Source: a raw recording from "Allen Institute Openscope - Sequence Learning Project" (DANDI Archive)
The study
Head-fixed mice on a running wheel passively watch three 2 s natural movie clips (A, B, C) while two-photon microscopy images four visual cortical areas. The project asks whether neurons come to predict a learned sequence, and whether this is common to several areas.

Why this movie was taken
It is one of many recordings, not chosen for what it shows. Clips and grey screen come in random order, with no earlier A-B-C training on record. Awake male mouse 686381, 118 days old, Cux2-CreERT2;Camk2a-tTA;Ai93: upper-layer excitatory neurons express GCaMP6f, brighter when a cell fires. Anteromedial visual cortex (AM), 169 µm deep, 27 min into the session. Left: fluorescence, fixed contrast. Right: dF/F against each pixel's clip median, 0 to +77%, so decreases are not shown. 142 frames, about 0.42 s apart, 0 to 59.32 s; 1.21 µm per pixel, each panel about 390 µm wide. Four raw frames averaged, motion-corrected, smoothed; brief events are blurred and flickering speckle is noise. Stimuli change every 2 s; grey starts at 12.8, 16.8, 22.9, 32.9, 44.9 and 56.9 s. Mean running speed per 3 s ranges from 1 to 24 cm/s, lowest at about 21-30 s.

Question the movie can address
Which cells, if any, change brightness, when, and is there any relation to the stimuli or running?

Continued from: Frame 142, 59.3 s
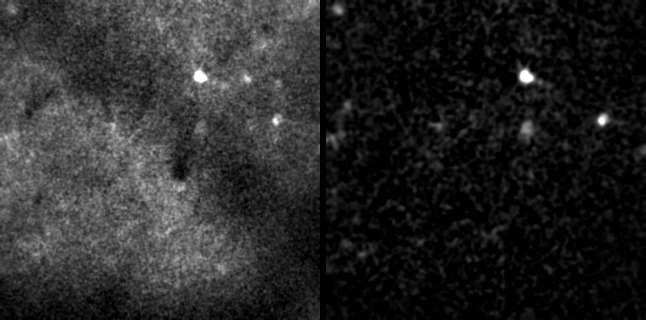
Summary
Layer 2/3 excitatory neurons in AM fired sparsely. Usually one to a few were strongly active at once, and the set changed within about a second. GCaMP6f reported each burst as a fast rise and slower decay, so each clip became a relay through different cells.

Each clip had its own recurring order. In clip B, from 0.8 s onward, a field-edge cell fired first, then the far-border cell and often neighbours; all nine showings had this order. In clip C, from 2.8 s onward, a shadow-border neuron fired early, then usually a partner about 60 µm away, then a distant pair near the clip's end. In clip A, two cells, one within the shadow and one across it, fired early (7.6, 19.4, 41.2–41.6, 53.4 s), usually followed by the rounder part of the two-lobed edge source. The simplest explanation is visual drive by successive features of three clips.

Grey ended these responses and engaged a small recurring set instead. That set was absent in the grey from 22.9 s, when running was slow, and clips C and A then evoked weaker versions of their usual responses until about 30 s.

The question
The movie answers it largely. Individual somata clearly brighten and fade, and their relation to the stimuli is strong. The population's time course in each of 29 stimuli, when compared with all the others, resembled its own kind best every time, far beyond shuffled labels; one return was also forecast. Grey changes the active set (13.5, 17.2–18.5, 33.7–34.5, 45.4, 57.6 s).

Running shows an association but not a cause. The five stimuli that began from 20.9 to 28.9 s, at 1 to 2 cm/s, evoked on average just under half the usual response for their kind, with a range from about 0.1 to 0.8. Outside that one period the trend with speed was weak, and clip B was never shown in it. In other AM recordings activity fell with running speed on average while reliability rose (PMC8967903), and the same mouse's AM still followed the clips in a mostly stationary session five days later. Arousal or another slow state could explain the dip. Learned prediction cannot be tested here.

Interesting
1. One soma is active in five of six grey periods (13.5, 17.2–18.5, 33.7–34.5, 45.4–46.7, 57.6–58.9 s), with a weaker field-edge partner and a third cell that vary in strength. None stood out at 23.6 s. They may respond to clip offset or be released from inhibition, perhaps depending on running. Fairly sure of the grey link, unsure of the cause. Test: many grey trials sorted by preceding clip and speed, with recordings from inhibitory neurons.

2. Two sites about 320 µm apart fire together late in clip C (4.6, 40.8, 44.6, 48.8, 50.9 and 52.6 s), more weakly during slow running. One lobe of the distant source also fires late in clip A without the other lobe or the far cell (20.2, 42.1, 54.3 s), so it is probably two neurons, and the co-firing needs only a shared visual trigger, not a connection. Fairly sure. Test: map receptive fields, and measure trial-to-trial correlations within repeats and in grey.

3. Neighbours 20–45 µm apart often prefer different clips or different moments of one clip: the clip B border cell and the clip C opener are 20 µm apart, and two edge cells fire in succession at 32.4–32.8 and 56.4–56.8 s. This suggests mixed local tuning. The 20 µm handovers at 2.9–3.4 and 38.7–39.1 s coincide with B giving way to C, so they need not involve local inhibition. Fairly sure. Test: faster imaging with single-cell optogenetic silencing.

